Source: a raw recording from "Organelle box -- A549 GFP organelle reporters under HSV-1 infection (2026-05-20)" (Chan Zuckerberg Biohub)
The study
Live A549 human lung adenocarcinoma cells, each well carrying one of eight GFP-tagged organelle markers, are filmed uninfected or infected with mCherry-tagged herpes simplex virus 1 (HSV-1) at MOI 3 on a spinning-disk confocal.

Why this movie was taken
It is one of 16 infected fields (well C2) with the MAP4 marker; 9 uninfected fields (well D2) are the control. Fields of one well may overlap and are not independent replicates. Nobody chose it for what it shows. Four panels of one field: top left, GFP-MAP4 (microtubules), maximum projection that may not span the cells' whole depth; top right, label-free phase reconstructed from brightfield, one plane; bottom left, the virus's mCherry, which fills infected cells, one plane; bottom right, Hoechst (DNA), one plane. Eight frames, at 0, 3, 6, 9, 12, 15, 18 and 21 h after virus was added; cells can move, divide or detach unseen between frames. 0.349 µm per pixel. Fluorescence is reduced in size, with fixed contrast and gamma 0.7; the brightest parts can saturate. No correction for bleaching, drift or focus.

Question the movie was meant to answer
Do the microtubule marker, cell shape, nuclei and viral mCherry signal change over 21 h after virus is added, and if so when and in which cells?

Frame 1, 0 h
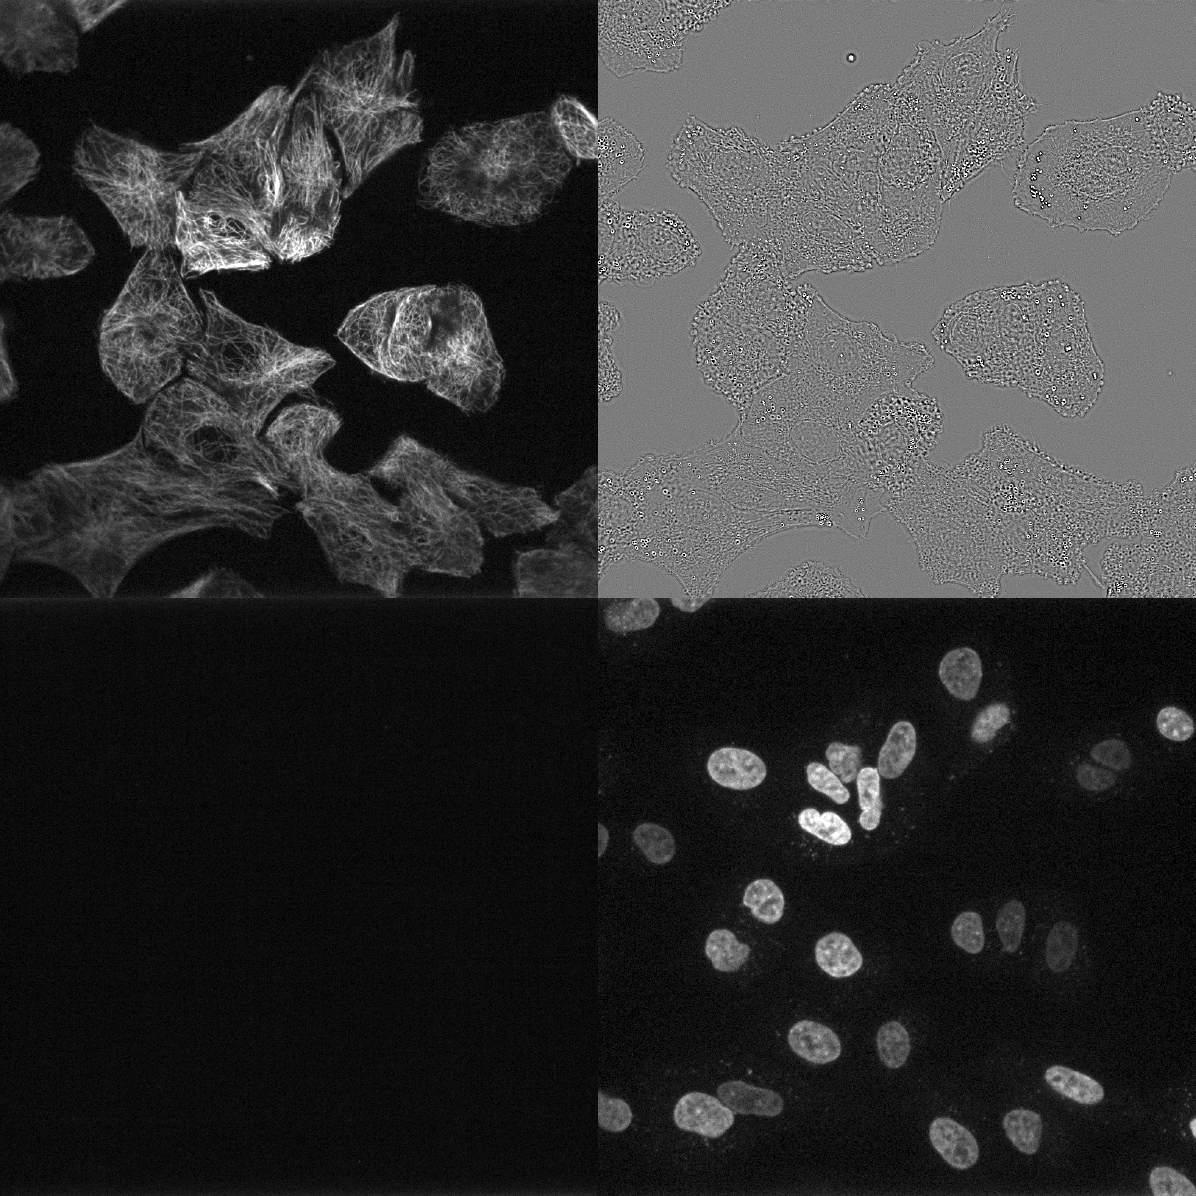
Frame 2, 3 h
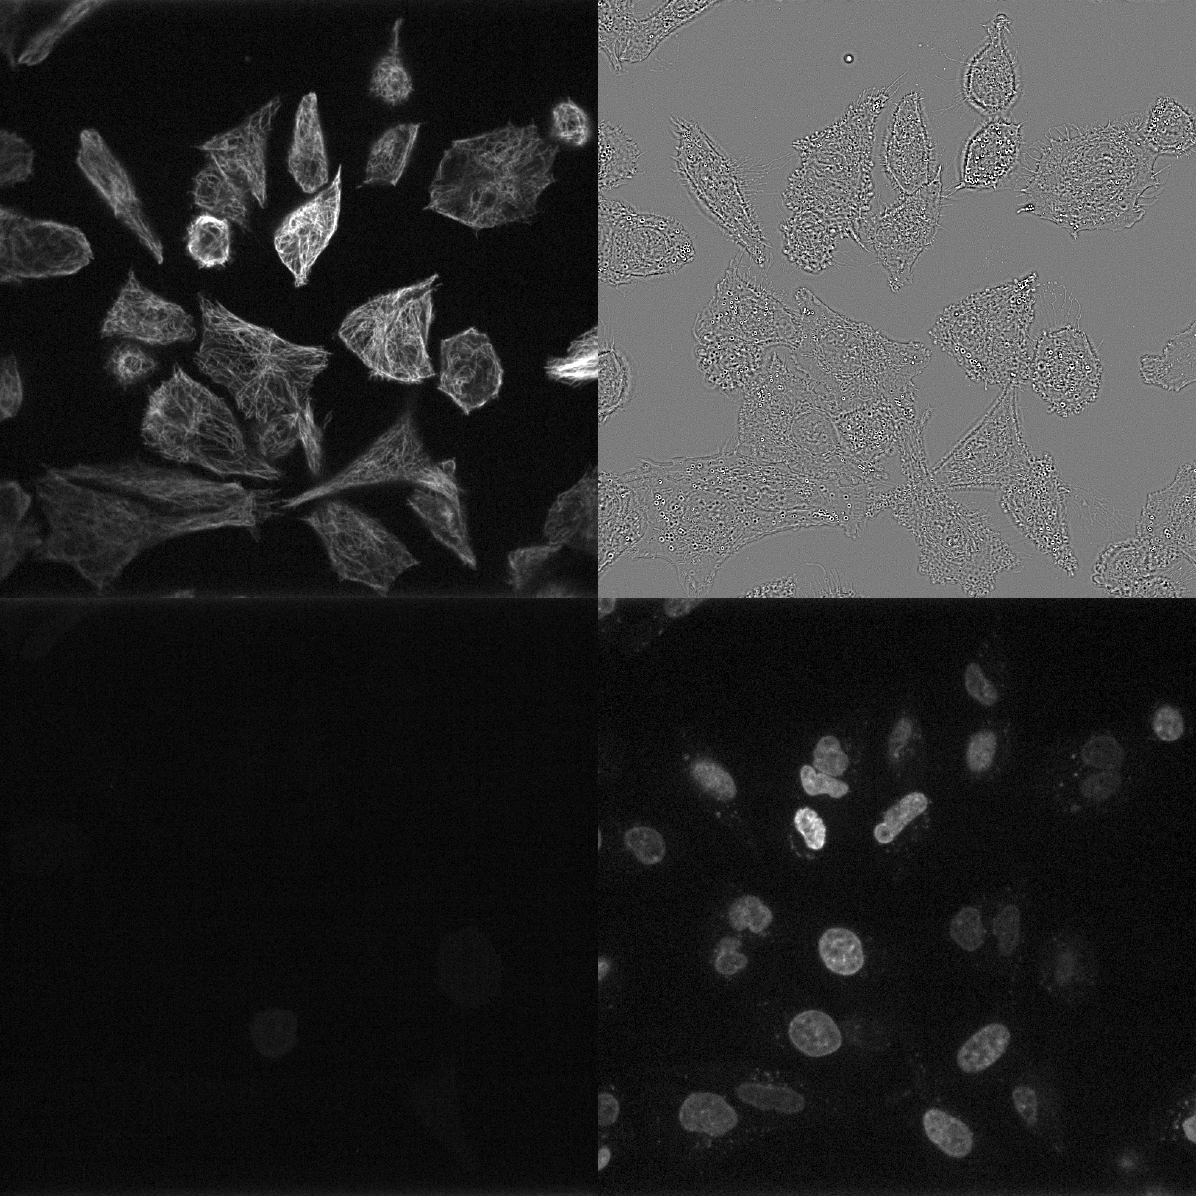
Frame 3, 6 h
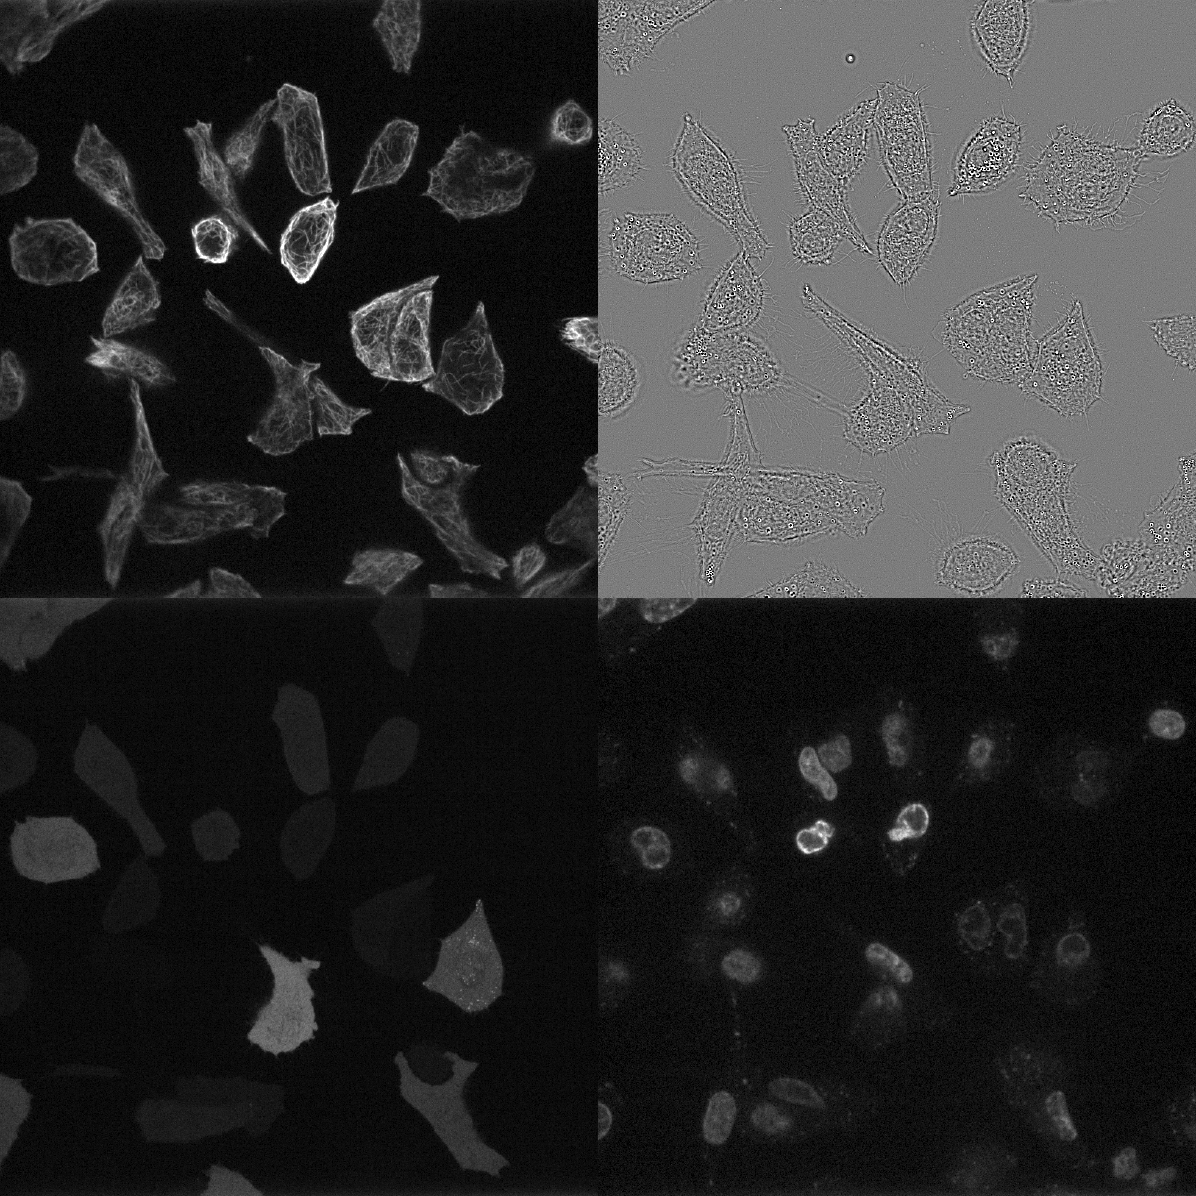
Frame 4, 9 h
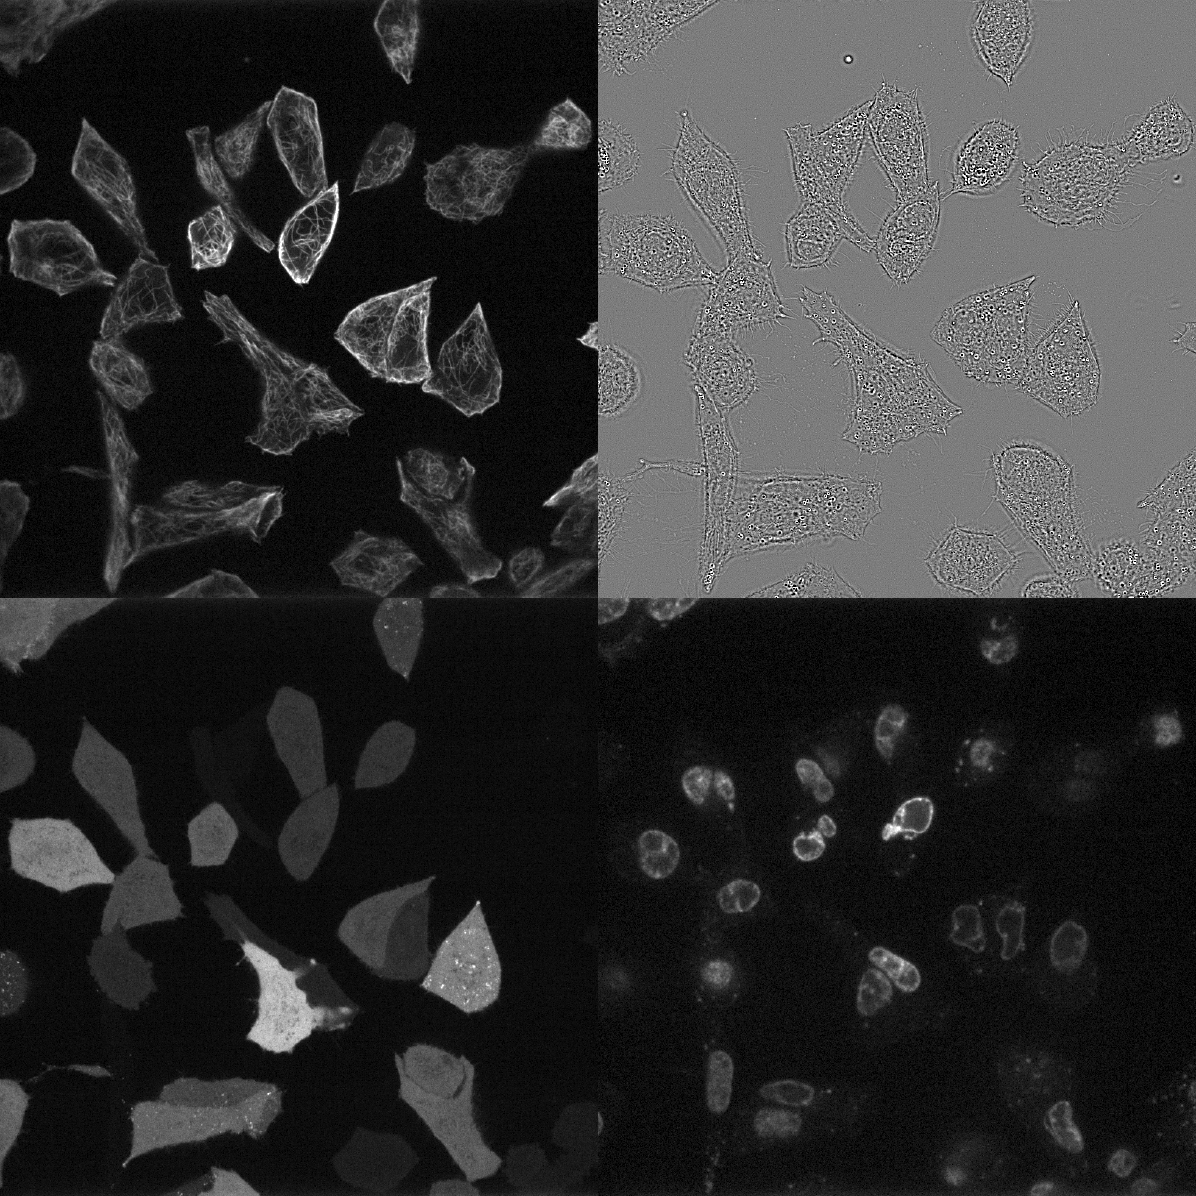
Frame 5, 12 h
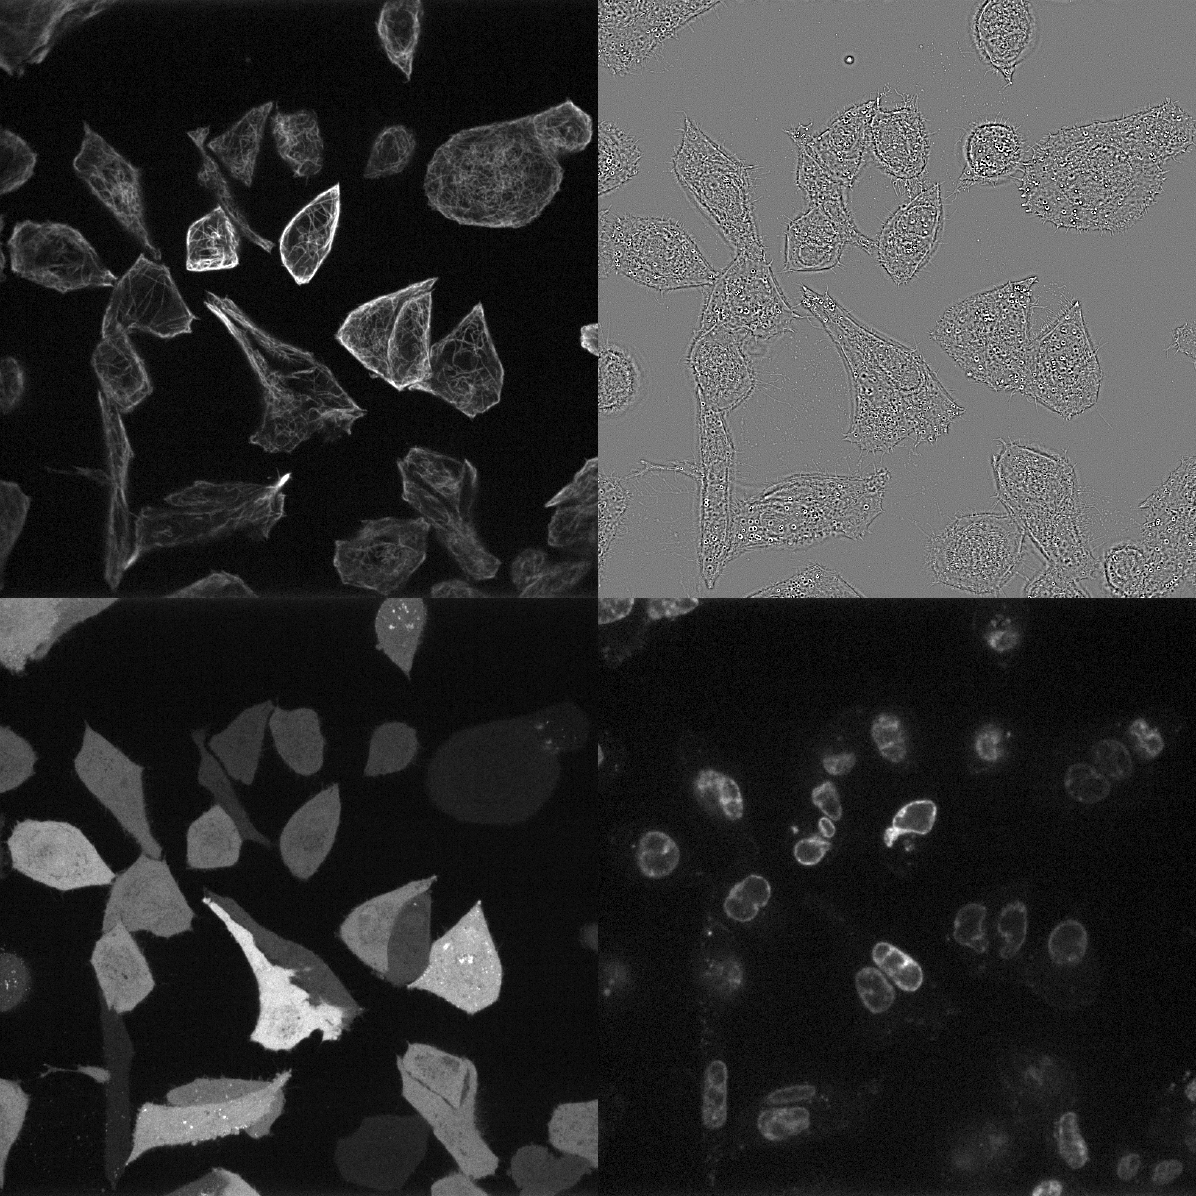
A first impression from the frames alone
Cells contract and separate before detectable reporter, island by island, then some flatten again. Seen: the upper island breaks into narrow cells with retraction fibres by 3 h, when mCherry is barely detectable in a few cells. The lower-left sheet is still spread at 3 h but has contracted by 6 h, including mCherry-negative cells. Some left-hand cells are flatter again by 9 h. Whole groups seem to respond together, rather than each cell following its own reporter onset. Inference: a tension or adhesion response to entry or immediate-early products, spread mechanically through cell contacts or by a paracrine signal, could explain both the early timing and the grouping. An uneven effect of the inoculum or medium change is the main rival.

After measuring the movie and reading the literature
Some cells shrink before the virus reporter shows
In one field given herpes simplex virus, lung cells pulled in their edges and separated within hours, and at least one did so well before it showed the virus's red marker and then flattened again, but neither the cause nor any signal passed between neighbours could be tested.

What could not be tested comes first. There is no density-matched mock, inactivated virus, inhibitor or sampling between 3 h frames, so neither the cause nor spread between cells is tested here. One infected well is compared with one denser control well.

The contraction itself is real. At 0 h the cells lie flat in touching sheets. By 3 h the upper island has broken into narrow or compact cells; by 6 h the lower-left sheet has too. Phase shows retraction fibres, and covered area falls in both GFP (0.54 to 0.31) and phase (0.60 to 0.46) from 0 to 6 h. The GFP projection may miss depth and the marker dims, but these cannot produce fibres or the phase loss in this field.

GFP area loss repeats in two of two other infected fields. Phase supports it in C2_3 but only at one threshold in C2_11. Three of three controls have more phase coverage at 6 h than at 0 h; yet none is in focus in GFP at both 0 and 3 h, and two dip at 3 h at the strict threshold when defocused. A handling effect on sparse cells therefore remains a serious rival.

Contraction before detectable reporter is firm in one of 17 followed cells. The large upper-right cell shrinks from 1824 to 762 um2 by 9 h at unchanged mCherry, and measures 1545 um2 at 12 h when mCherry appears. A rough count puts 10 of 12 cells that shrank by 3 h within the 0 h mCherry range, but those areas are unreliable. Against it, mean mCherry in the upper island rises faintly by 3 h (0.1 to 0.9) while the still-spread sheet does not (0.6 to 0.7). Reporter absence also does not mean virus absence.

The proposed group response is not established. The first region to contract had the weaker reporter later, which argues against reporter level setting the order. But two regions cannot test clustering, and the large cell contracts touching only one small neighbour. A left-edge cell becomes bright with little visible area change. Area change and reporter do not correlate, a weak null.

Respreading is partial: one cell nearly in full, one left-hand region in part, and the whole field only from 0.31 to 0.36.

The nearest paper opened reports contraction with recovery for vaccinia in HeLa, and HSV-1 effects from 8-10 h. What is left as new is earlier area loss in A549 and one cell's reversal near reporter onset. I call this a new case of a known kind. Density-matched mock and inactivated inoculum filmed every few minutes would decide it.

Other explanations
1. Inoculum, medium-change or sparse-culture effect, about 25%. For: starts in the first interval; infected fields are sparser; control mock handling is not stated; controls are defocused at 0 or 3 h. Against: area loss continues from 3 to 6 h, and to 9 h in one cell; controls grow 0-6 h.
2. Group response through contacts or a secreted signal, about 10%. For: two regions differ in timing, and the first to contract has the weaker reporter at 6-9 h (14.3 against 21.5; 36.2 against 61.1). Against: the large cell contracts while touching only one small neighbour, though a secreted signal would allow this. Spatial clustering was not tested; N = 2 regions cannot do it.
3. Contraction timed by each cell's own expression (a version of the best explanation). For: the slight 3 h mCherry rise in the island and not the lower sheet; in the right-hand trio the cell already positive at 3 h (4.9) looks smaller and separated, but its measured halving is affected by wrong splitting of the trio. Against: the large cell; a left-edge cell bright by 6 h whose visible area hardly changes (665/658/637 um2, cut by the frame); Spearman |rho| at most 0.28, p at least 0.28 over 17 cells. That null is weak because poorly split cells are included.
4. Phototoxicity, about 5%: controls were imaged alike and expand; dye- or reporter-dependent damage not tested.
5. Imaging artefact (projection depth, dimming, focus), about 5% as the main cause in C2_12: phase and retraction fibres agree. It can contribute to GFP loss, especially in C2_11.

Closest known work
Nearest opened: PMC6249643 (passages). Vaccinia-infected HeLa cells lose about 50% of volume by about 100 min, recover by about 180 min and shrink again. Same: early contraction with recovery. Differs: virus, cell, volume rather than spread area. The paper reports HSV-1 cytopathic effect from 8-10 h (MOI 10, HeLa; HSV sampled at 0 h and then 8 h on) and no volume oscillation for HSV. Left as new: loss of spread area by 3-6 h in A549 with HSV-1, and re-expansion near reporter onset in one cell.
PMC8500954 (passages): HSV-1 raises active RhoA about twofold and stress fibres in trabecular meshwork cells, reduced by Y-27632; MCP-1 also raises stress fibres. Supports plausibility of contractility or a secreted signal; different cell, fixed images.
PMC10374626 (passages): signalling change (p-ERK) in uninfected neighbours, and a smaller, rounder infected subpopulation with high viral expression; fixed cells.
PMC2882321 (passages): ICP0 dismantles microtubules, a different feature.
PMC13431605 (not opened, abstract opening): US3-driven F-actin remodelling. PMC6570482 (opened): no relevant passage found.

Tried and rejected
Watershed areas for all 17 cells: wrong splits in touching groups (for example the right-hand trio; D and I4 appear to grow), so the counts from a check are rough. The earlier draft's 'about halved' for trio cell T3 is withdrawn. First phase footprint counted fibres and was too loose; the stricter one matches GFP at 0 h in in-focus fields (IoU 0.84-0.89) but drops with defocus in controls. Per-cell mCherry in a check is contaminated near edges and in merged cells (0 h null reaches 3-12 levels), so it was not used. Spatial clustering not run: two regions. Mean-intensity or projection depth: the GFP maximum projection may not span the whole cell, and GFP dims in infected fields; hence the reliance on phase. C2_1 and three other controls not opened (limit of five).

